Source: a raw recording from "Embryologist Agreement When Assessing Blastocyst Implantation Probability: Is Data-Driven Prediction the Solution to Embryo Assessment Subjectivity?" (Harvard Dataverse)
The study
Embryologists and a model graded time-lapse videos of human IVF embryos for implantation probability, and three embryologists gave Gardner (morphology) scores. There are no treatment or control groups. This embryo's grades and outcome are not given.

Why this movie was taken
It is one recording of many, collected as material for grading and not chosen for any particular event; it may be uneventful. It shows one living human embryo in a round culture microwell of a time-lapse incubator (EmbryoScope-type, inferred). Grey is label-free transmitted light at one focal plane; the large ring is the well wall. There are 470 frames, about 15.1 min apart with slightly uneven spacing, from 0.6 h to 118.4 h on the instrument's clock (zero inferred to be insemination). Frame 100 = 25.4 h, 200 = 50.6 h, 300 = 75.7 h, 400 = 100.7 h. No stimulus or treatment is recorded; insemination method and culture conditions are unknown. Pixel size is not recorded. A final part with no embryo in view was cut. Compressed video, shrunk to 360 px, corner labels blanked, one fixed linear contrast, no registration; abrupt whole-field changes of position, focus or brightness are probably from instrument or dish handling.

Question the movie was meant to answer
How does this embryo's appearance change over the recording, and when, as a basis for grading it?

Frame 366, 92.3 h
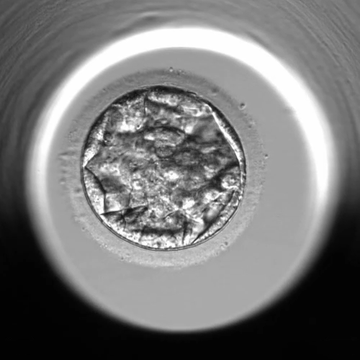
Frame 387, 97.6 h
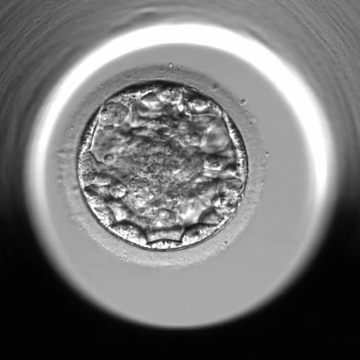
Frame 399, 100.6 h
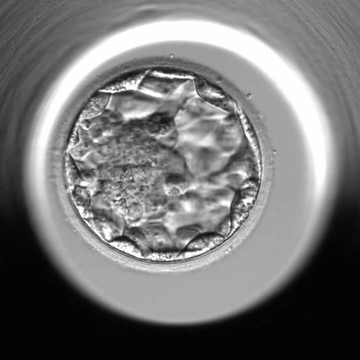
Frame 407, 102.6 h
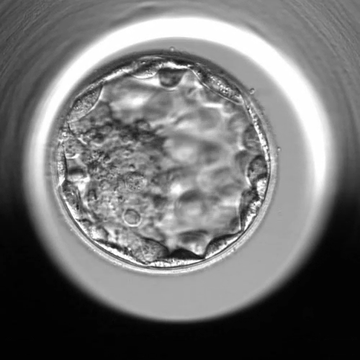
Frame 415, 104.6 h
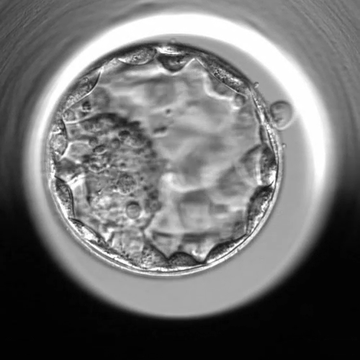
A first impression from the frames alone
The main cavity seems to reopen on a different side after the first collapse. Seen: at 94.8 h the clearest compartments lie along the left flank and at the lower right, around a central granular mass. After the 95.6 to 96.1 h shrinkage they are largely lost. By 98.6 to 100.6 h the large clear space lies under the upper and right walls, and granular cells later occupy the left flank. The long straight trophectoderm cell on the upper left keeps about the same position from 94.8 to 98.1 h, which argues against a large early rotation. Inference: the first collapse may erase one cavity layout and let the embryo choose another, so the final embryonic-abembryonic axis could be set after refilling, not at first cavitation. Axial rotation or a changed focal level could mimic this.

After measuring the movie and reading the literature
Early fluid pockets compete; no clear axis reset
In one human embryo the clearest fluid pockets moved from the left to the right across a brief shrinkage, but the right side is also where the first clear pocket had opened hours earlier, so the movie does not show the embryo choosing a new axis.

The deciding tests, other focal planes and following each pocket through the collapse, cannot be run on this single-plane movie. What follows rests on one event in one embryo.

A blastocyst acquires its first axis when one fluid cavity wins and the inner cells end up opposite. The first reader proposed that this embryo opened its cavity on the left, lost it in a small collapse, and reopened on the right, resetting the axis.

The shrinkage is real: fitted radius falls from 86 to 80 pixels between frames 379 and 382, about 13% in area, and recovers by frame 388. The change of dominance is real too. The left share of detected pocket area falls from 41-59% to 3-10% across the event, and granular tissue comes to lie on the left. Frame-to-frame wall alignment shows no in-plane turn, and zona sharpness shows no focus jump. Roll out of the plane remains possible.

The claim of a new side fails when the movie is read from earlier. At frames 355-366, 69-96% of detected pocket area lies under the upper-right wall. Mean pocket direction goes from 318-320 degrees to 158-189 and, after the collapse, to 326-342. The upper-right pocket fades at frames 372-374, before any collapse, as the wall cell above it rounds into two. Dominance therefore shifted once without a collapse. The lower-right pocket existed before the collapse, and fluid was there again afterwards. There was no single cavity or axis to erase.

Some measurements weaken my reading. Overlap of the first and later pocket maps is not significant against rotation (rank about 0.15), the upper-right pocket was nearly gone in this plane at frame 374, and the fluid under the top wall has no clear precursor. Reopening of the same compartment is inferred.

None of three other recordings shows a clear side switch, but only FVHC_1454 tests it: two of two shrinkages refill at sites already open, though dominance may change after the first. FFDW_73 and EIBU_1092 have no full collapse. The late shrinkage in the main movie leaves the inner cell mass in place.

This fits published biology. In mouse, multiple pockets at the base of trophectoderm cells coalesce into the abembryonic pole (PMC6912163), and theory treats this as coarsening to one winner (PMC8445475). A review discusses collapse as a force that may rearrange human inner cells (PMC11532623). Collapse papers, in the passages read, score size and outcome. What is left as new is one human example; whether the contraction caused the change is untested. The ordinary reading is multi-pocket cavitation with a weak contraction on the way.

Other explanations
(a) The collapse resets the axis (first reader): about 10%. For: left share of pocket area falls from 41-59% to 3-10% across it. Against: no single cavity or axis existed beforehand; the upper right was the first site; 3 other shrinkages (2 in FVHC_1454, the late one here) keep their sites. (b) Out-of-plane roll or a different depth in focus as the main cause: about 12%. For: one plane, strong wall remodelling, poor long-range wall matching. Against: adjacent-frame wall alignment, flat zona sharpness, left wall cells followable through frames 380-384. Not excluded. (c) Wall-cell rounding or division alone closes and opens pockets: about 3% as sole cause. Rounding is seen at frames 372-375; causality untested.

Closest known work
Nearest: PMC6912163 (passages read): mouse; multiple fluid pockets at the base of trophectoderm cells coalesce to form the abembryonic pole; also deflates late lumens mechanically. Same: many pockets, one winner. Differs: mouse, and the passages read do not treat cavity side after spontaneous collapse. PMC8445475 (passages read): theory of pockets coarsening to one cavity whose position pumping can bias; no human embryo. PMC11532623 (passages read): review; multi-point cavitation with one dominant blastocoel, and collapse/re-expansion potentially separating the human inner cell mass; about twinning, not side. PMC10546075 and PMC6993166, passages read: collapse scored by size and outcome; the former cites a weak category below 20% volume loss, close to this event. Left as new: only a single human example of visible pocket dominance changing across a weak contraction.

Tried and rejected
A strict smoothness threshold (high-pass SD below 6) missed visible pockets before frame 390 and was dropped; thresholds 8, 9 and 11 replaced it, with the threshold-9 outlines checked against images. The mask also catches some dark out-of-focus core tissue (visible at frames 382-384 and 390-399), so absolute areas are approximate. At threshold 11 the upper right is already 3.6-4.1% at frames 376-378. Rotation-null tests of profile correlation and map overlap were not significant for my reading. The circle fit is only approximate after about frame 410; the late collapse was judged by eye. First script failed on a missing module. Picture excerpting mattered: starting at frame 376, as the first reader did, hides the earlier upper-right pocket. Compression, downsizing and the single plane could hide or invent individual pockets but not the whole-embryo shrinkage.

